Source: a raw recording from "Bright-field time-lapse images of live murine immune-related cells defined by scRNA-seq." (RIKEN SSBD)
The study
The depositors filmed single live mouse cells in bright field (Nikon Ti2-E, 20x objective), isolated each with an automated cell picker and profiled it by single-cell RNA sequencing, which gave its type. One set covers three cell lines (T cell, leukemia, hematopoietic progenitor); the other covers primary peripheral blood mononuclear cells (CD4+ T, CD8+ T and B cells).

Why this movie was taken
It is one of many in the blood-cell set, linking a cell's label-free images to its sequenced type. This cell was typed as CD4+ T. There is no marker: grey levels are optical contrast and depend on focus. Single panel, one focal plane, 30 frames 1 min apart, 0 to 29 min. The field is a 32 x 32 µm crop, enlarged 4x (bicubic) from 100 x 100 pixels (0.08 µm per pixel as shown), so fine detail is limited. Contrast is fixed; no frames were dropped or averaged. The crop appears to be re-centred on the cell in each frame (inferred), so travel cannot be read. No treatment, stimulus or control is recorded; medium, temperature and substrate are unknown.

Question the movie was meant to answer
What do the shape, outline and internal texture of a live CD4+ T cell look like over about half an hour, and do they change?

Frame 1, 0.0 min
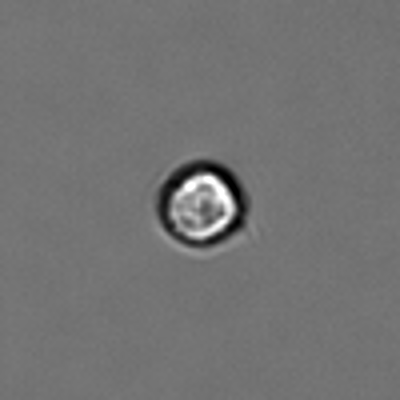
This CD4+ T cell is a small circulating lymphocyte, a helper cell that stays quiet until its receptor meets peptide on MHC class II. In such cells generally, a nucleus packed with condensed chromatin fills most of the volume, leaving a thin shell of cytoplasm with a few mitochondria. Beneath the membrane, an actin cortex pulled by myosin II keeps the cell round and supports short microvilli. When chemokines or adhesion polarise the cell, actin pushes out a leading edge and myosin gathers a uropod behind. With no stimulus recorded, the movie probes how much the cell reshapes itself unprompted.

The cell now looks compact and probably resting: it is about 7 µm across including its dark optical rim, unspread and intact, with no lamellipodium or blebs. Cortical tension seems to dominate, but not evenly, because one side is drawn into a blunt corner. A faint, thin strand about 1 µm long leaves the membrane near that corner; it could be a retraction fibre, a long microvillus or the tip of a small uropod, and one frame cannot separate these. The mottled interior probably reflects chromatin clumps and overlying organelles, though focus also shapes this texture.

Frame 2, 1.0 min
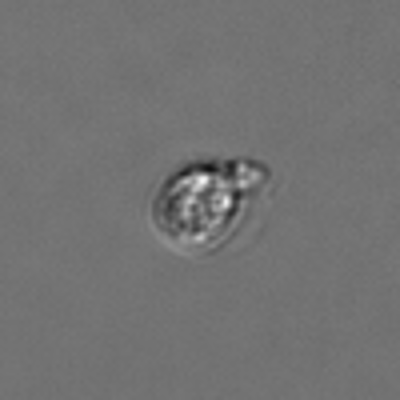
The T cell breaks symmetry within a minute: the round body becomes an oval, and a knob about 3 µm long and 2 µm wide extends from one end behind a constricted neck. A very faint margin also reaches about 1.5 µm beyond the flank next to the knob, probably a thin sheet of cytoplasm, though an optical fringe could add to it. The earlier reading of a resting cell held together by cortical tension therefore no longer fits.

The cell is also moving: against the fixed grain of the background it shifts about 9 µm in this minute, by crawling or because fluid carries it. The knob points away from the direction of travel, about a third of a turn from it. It is probably a uropod, the myosin-rich rear where polarised T cells gather organelles, because it holds several granules and a neck suggests local actomyosin contraction. A leading pseudopod is less likely given that direction. A fresh bleb is also less likely, as blebs usually start clear of organelles, and an attached platelet or fragment is not excluded. The thin strand is no longer visible, so continuity with it is unproven.

The thick optical rim has faded and more granules show inside; the cell may have flattened, but a focus shift could do the same.

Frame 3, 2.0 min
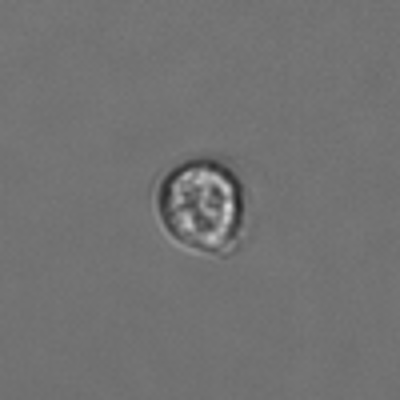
The T cell rounds up again, so its polarised shape lasted no more than about two minutes. The knob and its neck are gone, and the outline is a smooth, slightly tapered body about 7 by 8 µm. Cortical actomyosin has probably pulled the knob's contents back into the body, which needs only a brief imbalance between tension and protrusion. The knob could instead have swung above or below the focal plane, because the cell moves about 11 µm in this minute and may roll, or been a loosely attached platelet or fragment that left.

Such rapid loss weakens the earlier uropod reading, since an established uropod usually persists for minutes in migrating T cells; a transient protrusion now fits at least as well.

A small, pale bulge about 1 µm across sits at the tapered end, roughly a quarter turn from the knob's site and on the flank where the thin sheet lay. Lacking visible granules, it could be what remains of that sheet, a small bleb or a thin pseudopod, or the knob's remnant if the cell rotated. The thick dark rim has returned, consistent with a taller cell, or refocusing.

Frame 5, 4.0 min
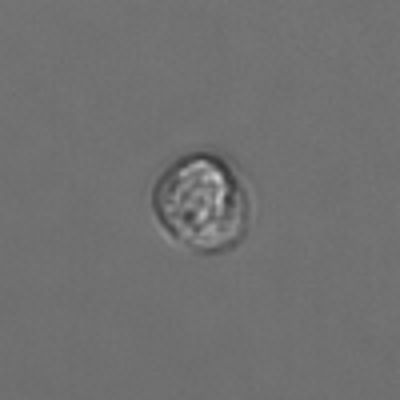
The T cell pushes out a broad lobe in the direction it is travelling and then begins to merge it with the body. By 3 min, a pale lobe about 6 µm wide reaches about 2 µm beyond the rounder, darker-rimmed body, on the same side as the small bulge and the earlier thin sheet. That bulge was therefore probably the start of this protrusion rather than the old knob's remnant. The cell moves 10–12 µm per minute here, and the lobe points within about 20° of that path.

The faint rim suggests thin cytoplasm, and the forward position favours an actin-driven pseudopod, perhaps spreading on the substrate. A large bleb, pushed out by pressure and later refilled, remains possible, and frames a minute apart cannot separate these. Fluid could also be carrying the cell, with the lobe facing forward by chance.

By 4 min the lobe reaches less far and its boundary with the body has blurred, leaving an oval about 8 µm across with a kink on one flank. Cytoplasm and organelles are probably moving into the lobe as its outer edge draws back. The outline is wider than at 2 min, consistent with flattening that unfolds stored membrane, although focus may contribute.

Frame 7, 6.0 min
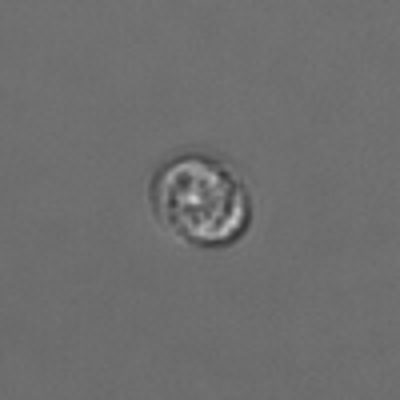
The T cell keeps its lobe rather than fully absorbing it, so my description of the lobe merging with the body was premature. By 5 min the cell has rounded up to about 8 µm across, with a thick rim, yet a crescent of cytoplasm 1–2 µm wide still caps the same side, set off by a kink in the flank. At 6 min the crescent remains, with a darker, firmer edge and a notch on each flank.

A dark, curved boundary separates the crescent from the mottled interior. It is probably the nuclear edge with organelles packed against it, though a remnant of the old cortex beneath a bleb could look similar. Persistence for at least three minutes favours a stabilised pseudopod over a single bleb, which typically retracts within a minute or two; repeated blebbing there remains possible.

At 6 min the opposite rim pales and dark granules line up inside it, so the cell may be thinning or tilting there; focus could contribute.

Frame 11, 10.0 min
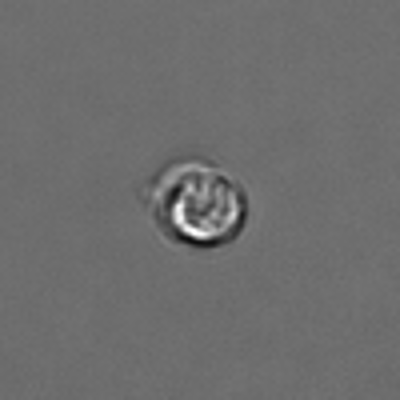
The T cell goes through what looks like a contraction cycle, perhaps moving its contents from one half to the other, while its travel slows from about 8 to 5 µm per minute. By 7 min the crescent has grown into a lobe nearly as large as the old body, still on the forward side, with notches on both flanks suggesting an actomyosin constriction between them. The outline turns angular at 8 min, ragged opposite the lobe. By 9 min the cell is about 9 µm long, with the denser, thick-rimmed part on the lobe's side and a thin, pale half opposite, now lying across or slightly behind the path of travel.

This fits amoeboid motility: a protrusion fills, the nucleus may squeeze through, and the rear is pulled in. But the cell goes no faster during the cycle, so shape change and travel need not be coupled. The pale half could instead be a new protrusion or bleb, and a cell rolling along the dish could mimic the exchange.

By 10 min the body is rounder, with a narrow pale cap and a faint tuft, perhaps retraction fibres. Its stronger contrast suggests a taller cell, or refocusing. The crescent was therefore less stable than I proposed.

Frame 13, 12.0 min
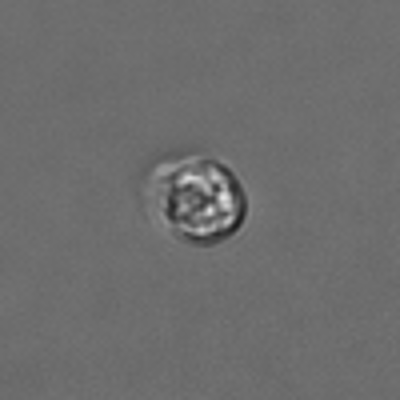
The T cell narrows its pale cap without fully taking it in, then widens it again within a minute on the same side. At 11 min the cell is nearly round, about 7 µm across, and the dense, granular body has moved closer to the membrane; a pale margin of about 1 µm with a faint outer edge still covers the cap's site. Cortical tension has probably drawn most of the protrusion back.

By 12 min the body has a dark boundary there again, and a faint, granule-free veil extends about 2 µm beyond it, with a brighter blunt corner at one end. So little contrast suggests a thin actin-rich sheet, such as a small lamellipodium or pseudopod, though a bleb or an out-of-focus fold could look similar.

This side has therefore stayed protruded from 10 to 12 min, through lasting actin activity or a locally weak cortex. The veil does not lead the cell: it lies toward the rear flank, while the cell travels only about 3–5 µm per minute. The persistence weakens my reading of the 10 min tuft as retraction fibres, which may instead have been part of the same protrusion's edge. The granules are also rearranged, by internal flow, rotation or refocusing.

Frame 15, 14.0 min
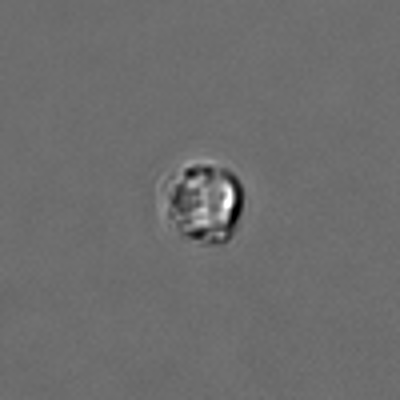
The T cell withdraws its thin veil within a minute and rounds up, then loses that even shape just as fast. At 13 min it is a nearly perfect disc about 7 µm across with a finely mottled interior and no pale margin, so cortical tension has probably pulled the protrusion in. The protrusion on that side had lasted from 10 to 12 min, widening and narrowing, so the actin activity or weak cortex behind it seems to last a few minutes rather than to be fixed.

By 14 min the cell is slightly narrower, about 6 by 6.5 µm, and divided: a smooth, thick-rimmed half faces away from the former veil, and a ragged, darker half lies toward it. Dark clumps sit at opposite ends near the junction, and a knob about 1.5 µm wide bulges beside one. Uneven actomyosin contraction probably wrinkles the ragged cortex and presses organelles aside, with the knob a small bleb or pseudopod. A tilted cell or membrane folds could look similar, and focus may exaggerate the contrast.

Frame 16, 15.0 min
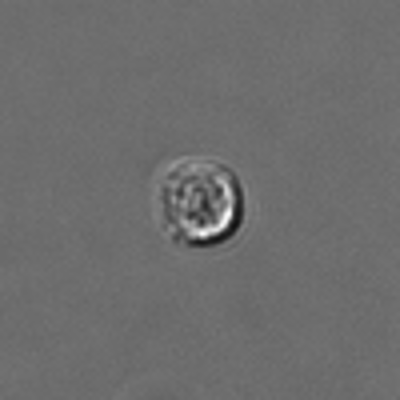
The T cell relaxes from its wrinkled, two-part shape within a minute and rounds out to about 6.5 by 7 µm. The knob is gone, and a smooth, thick rim now curves through its former site, so the knob was probably a short-lived bleb or pseudopod that the cortex drew back, though rotation could hide it. The dark clumps at the two ends have also gone, so they were probably transient folds or crowded organelles rather than lasting structures.

Mottled dark spots now fill a central area about 4 µm wide, probably chromatin clumps with organelles around the nucleus. The rim stays weak and slightly ragged on the former veil side, where a pale margin roughly 1 µm wide surrounds the denser interior and a tiny dark tag sits at its end. This is probably thin cytoplasm, giving modest support again to a side prone to protrude, but a tilted cell or uneven focus could produce the same asymmetry.

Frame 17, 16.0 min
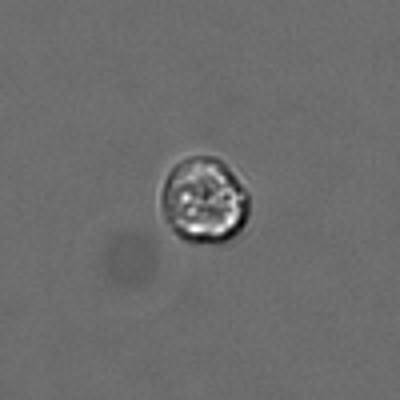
The T cell shifts its shape change to the opposite side: the former veil side closes into a smooth, continuous rim, while the far side draws out into a blunt corner beside a flattened flank. The cell is now about 7 µm across in both directions. Cortical tension has probably smoothed the ragged margin, and local actin protrusion or uneven contraction may have made the corner. A dark granule lies just inside it and a small bright spot interrupts the rim, so the corner could be a small pseudopod, a starting bleb or a membrane fold.

This weakens my idea of one side prone to protrude, unless the cell rotated and carried that side round. Two bright spots replace part of the central mottling, probably vesicles or gaps between organelles, though refocusing could also create them.

The cell also moves about 13 µm in this minute, three times its pace of the minutes before, although it has no leading edge; fluid may therefore be carrying it. The move brings it within about 2 µm of a round, out-of-focus object about 5 µm wide. No contact is visible, so nothing shows that it triggers the corner.

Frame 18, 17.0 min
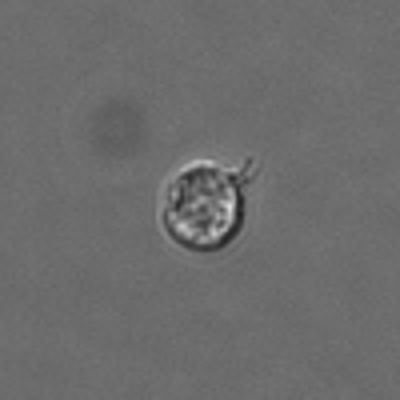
The T cell extends or exposes a thin process about 2 µm long. It leaves the membrane through a dark base, about an eighth of a turn from the 16 min corner, which has smoothed away. The process shows as two roughly parallel lines, so it may be paired filaments or the edges of one narrow tube. An actin-filled filopodium, a long microvillus or a retraction fibre pulled out by adhesion could each look like this; lymphocyte microvilli can reach several microns (PMC7516127). It resembles the strand at 0 min, but nothing shows that the same structure persisted.

The body is now about 6.5 by 7 µm. The smooth rim on the former veil side has broken, leaving a pale pocket outside a dark inner band, probably a small bleb or thin cytoplasm. That revives modestly the idea of a protrusion-prone side, though tilt or focus could contribute.

The cell travels almost 11 µm past the round object, which stays still against the background. The process leaves the trailing half of the cell, so a tether or retraction fibre drawn out by the movement gains some support, although no attachment point is visible.

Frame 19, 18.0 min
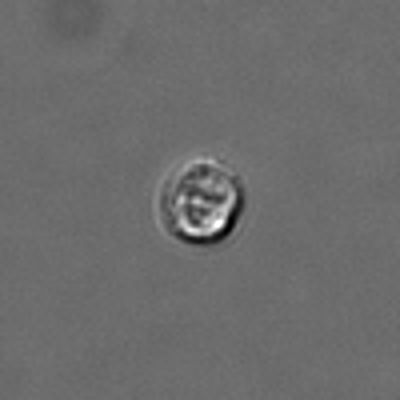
The T cell loses its thin process and widens the thin cytoplasm on the former veil side. The process was visible only at 17 min, so it was probably a filopodium, microvillus or tether that was reabsorbed or let go; it could also have left the focal plane. Its dark base has flattened into the membrane, with no knob left behind.

The pale pocket has become a low-contrast crescent about 1 µm wide along most of that flank, outside a bright boundary around the mottled body. Cytoplasm has probably spread there behind weak actin protrusion. Its length makes the small bleb I suggested less likely, and the return strengthens the idea of a recurrently protruding side, though tilt could also expose such a band. The crescent lies along the cell's flank rather than ahead of it, so it is not a leading edge for the continuing travel of about 10 µm in this minute.

The opposite rim darkens and the interior forms coarser bands, probably from a taller or shifted body, or refocusing. The cell's overall size barely changes, so it seems to redistribute its contents rather than spread. The still object falls farther behind, without visible contact.

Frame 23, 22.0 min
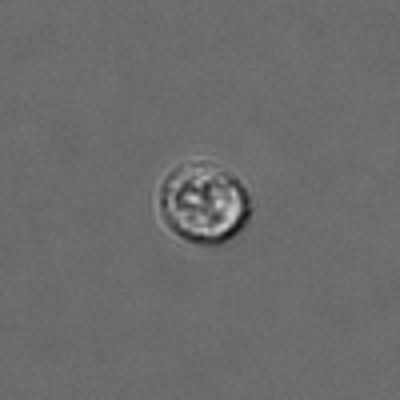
The T cell keeps remodelling its edge without settling into a polarised shape, while it travels on at about 5–8 µm per minute. The crescent on the former veil side does not grow into a leading edge. At 19 min the body is a tilted oval with a ragged margin there, and by 20 min it is nearly round with a continuous rim. The margin turns ragged again at 21 min and is smooth at 22 min, with the cell about 7 µm across. Cortical tension probably keeps pulling in small actin ruffles or shallow blebs, although rolling or small focus shifts could produce a similar alternation.

At 22 min a pale margin about 1 µm wide lies next to the former veil side, and a small point interrupts the opposite rim, probably new minor protrusions or membrane folds. Dark clumps keep rearranging, probably organelles around a turning nucleus.

The far rim stays darkest in these frames, as it has since about 10 min, whereas in the first minutes another side was darkest. Lighting or tilt that changes as the cell crosses the field may contribute to the asymmetry; I put too much weight on a fixed protruding side. The cell has left the still object behind, yet the reshaping continues, so it needs no visible neighbour.

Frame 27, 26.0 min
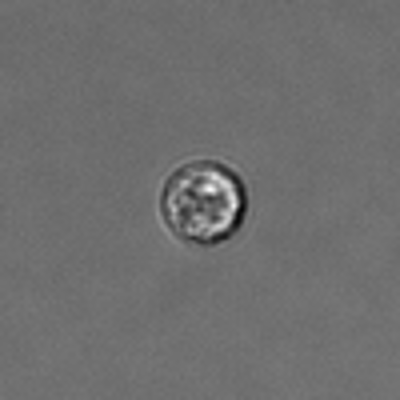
The T cell makes one more brief protrusion and then returns to a very round form. At 23 and 24 min it stays about 7 µm across, while its edge and internal clumps rearrange. At 25 min the flank facing away from the darkest rim tapers into a beaded tuft about 2 µm long, and by 26 min the tuft has gone, leaving a nearly circular outline with a continuous rim.

The cell makes some of its fastest moves here, about 13 and 14 µm per minute around 24 min, with no leading lobe or uropod. Chemokine-driven migration usually comes with an elongated shape and clear front–rear asymmetry (PMC4865483), so fluid is probably carrying or rolling this cell, though crawling is not excluded.

The tuft's tapered base suggests that the cell's own membrane was drawn or pushed outward, and it sits on the flank, across the direction of travel. The beads could be clustered small blebs, or short microvilli or ruffles seen end-on; a briefly touching platelet or fragment is less likely. Cortical actomyosin probably pulled the tuft back in.

The tuft lies roughly on the former veil side, so my 22 min correction may have gone too far, though rotation prevents matching membrane sites. Since the larger lobes of 3 to 9 min, protrusions have been smaller and short-lived, so cortical tension now seems to prevail.

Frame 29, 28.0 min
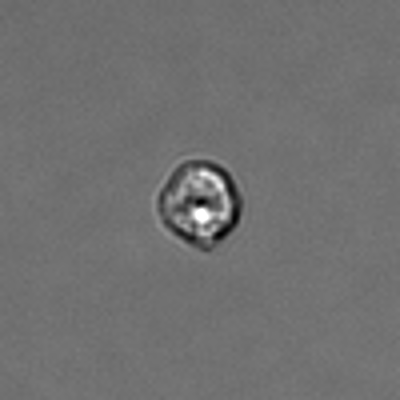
The T cell holds its round form for one more minute, then contracts unevenly and pushes out a small tip. At 27 min it is still about 7 µm across, but the rim on the former veil side is beaded, probably from small ruffles, microvilli or membrane folds. By 28 min the outline is angular, with straightened flanks meeting at a pale tip about 1 µm long, roughly a quarter turn from that side. The dark rim is interrupted at the tip's base, so local cortical weakening may have let a small bleb form, or actin may be pushing out a pseudopod. The tip faces the direction in which the cell is moving, about 10 µm in this minute, so a trailing attachment is unlikely.

A very bright spot about 1 µm wide with a dark partner appears near the cell's centre. It is probably a refractile vesicle, lipid droplet or deep surface fold moved into focus, since a new organelle of that size is unlikely within a minute.

My view that cortical tension now prevails was premature: roundness remains a temporary state.

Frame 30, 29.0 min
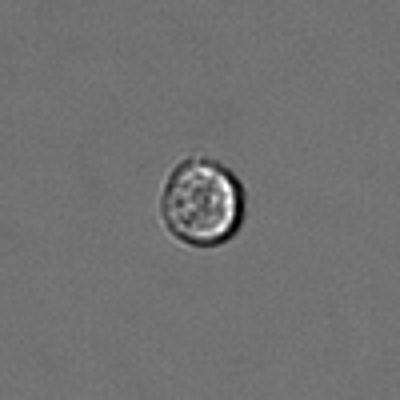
The T cell draws its tip back in and rounds up within a minute, as it has done repeatedly. It is now about 6.5 by 7 µm, with straightened flanks bowed out again and an unbroken rim across the tip's former base, so cortical actomyosin has probably resealed and smoothed that region. A narrow gap now interrupts the rim almost opposite; it could be a starting bleb, a small membrane fold, or the old site carried round by rotation.

The very bright spot and its dark partner are gone, leaving fine mottling, probably chromatin and organelles, with a few dark granules toward the former veil side. Since the spot came and went with the angular shape, a surface fold or lens-like bulge now seems likelier than a droplet, though a droplet could have left focus.

Over the half hour, the cell stays intact and changes shape from minute to minute without keeping a front and rear, yet it moves about 240 µm along an almost straight line. Self-driven T cells usually wander, so fluid flow is the likelier carrier, and rolling may contribute to the changing outlines. They still suggest an active cortex, but whether the cell also crawled or was stimulated remains unknown.

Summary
This CD4+ T cell keeps changing shape through a probable contest between actomyosin cortical tension, which rounds it, and actin protrusion or pressure-driven blebbing, which deforms it. Stored membrane folds probably allow these changes without lasting growth. Meanwhile it moves about 237 µm in a nearly straight line (net displacement 0.99 of path length), at 3–14 µm per minute, measured against the fixed grain of the background. Compact at 0 min, the cell carries a granule-containing knob at 1 min and rounds up by 2 min. From 3 to 9 min it shows its largest remodelling: a pale lobe about 2 µm long, facing the direction of travel, becomes a crescent by 5–6 min, then enlarges as dense contents appear to shift between halves. This resembles an amoeboid contraction cycle, although rolling could mimic it. Later protrusions are smaller: a pale margin that persists from 10 to 12 min, a thin process at 17 min, a crescent at 18 min, a beaded tuft at 25 min and a tip at 28 min. The cell rounds up repeatedly, including at 13, 26 and 29 min. It stays intact, mostly 6–8 µm across, and never keeps a stable front and rear.

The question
The cell is usually a compact, round to oval body with a mottled interior, and its outline clearly changes, often within a minute. The smooth disc at 13 min, crescent at 6 and 18 min, ragged margin at 15 min and angular outline at 28 min show this range. The projected outline also shrinks by about a tenth and becomes rounder over the movie, although focus may contribute. The internal pattern is largely replaced every minute: allowing for rotation in the plane, neighbouring frames match barely better than frames 13 min apart. Whether organelles move, the cell rolls or focus shifts cannot be separated. The answer is therefore clear that shape, outline and texture change, but uncertain about the cause. One cell cannot show what is typical, but another CD4+ T cell from the same plate also formed a brief taper and a bulge, with a similarly changing interior, while staying within 2 µm of its start. Such reshaping therefore does not require travel. Activation remains unknown.

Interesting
First, the cell travels far without polarising. It moves as fast when round, 13–14 µm per minute around 24 min, as with a forward lobe at 3–4 min, and it slows to about 4.5 µm per minute between 7 and 15 min. This speed is within the range of crawling T cells (13–15 µm per minute toward chemokine, PMC2845813), but T cells in tissue mostly follow undirected random walks (PMC7237209). Fluid flow carrying or rolling a loosely attached cell therefore seems likelier; stage movement is not fully excluded. I am confident of the motion, less of its cause. Killed cells or beads in the same well, and myosin or actin inhibitors, would separate drift from crawling.

Second, the largest lobes come before 10 min. The cell may be settling after handling, may briefly crawl with a leading pseudopod, or its nucleus may pass through a constriction at 7–9 min. Confidence is low, because this is one cell without a nuclear marker. A nuclear dye, three-dimensional imaging and longer recordings after different rest times would help.

Third, thin cytoplasm often reappears opposite the darkest rim, as at 10–12, 15 and 18 min. This could reflect a locally weak cortex or a hidden polarity. Confidence is low: the darkest rim lay on another side in the first minutes, and rolling, tilt and lighting that varies along the cell's path could contribute. Changing the illumination direction and tracking membrane-bound beads would test it.

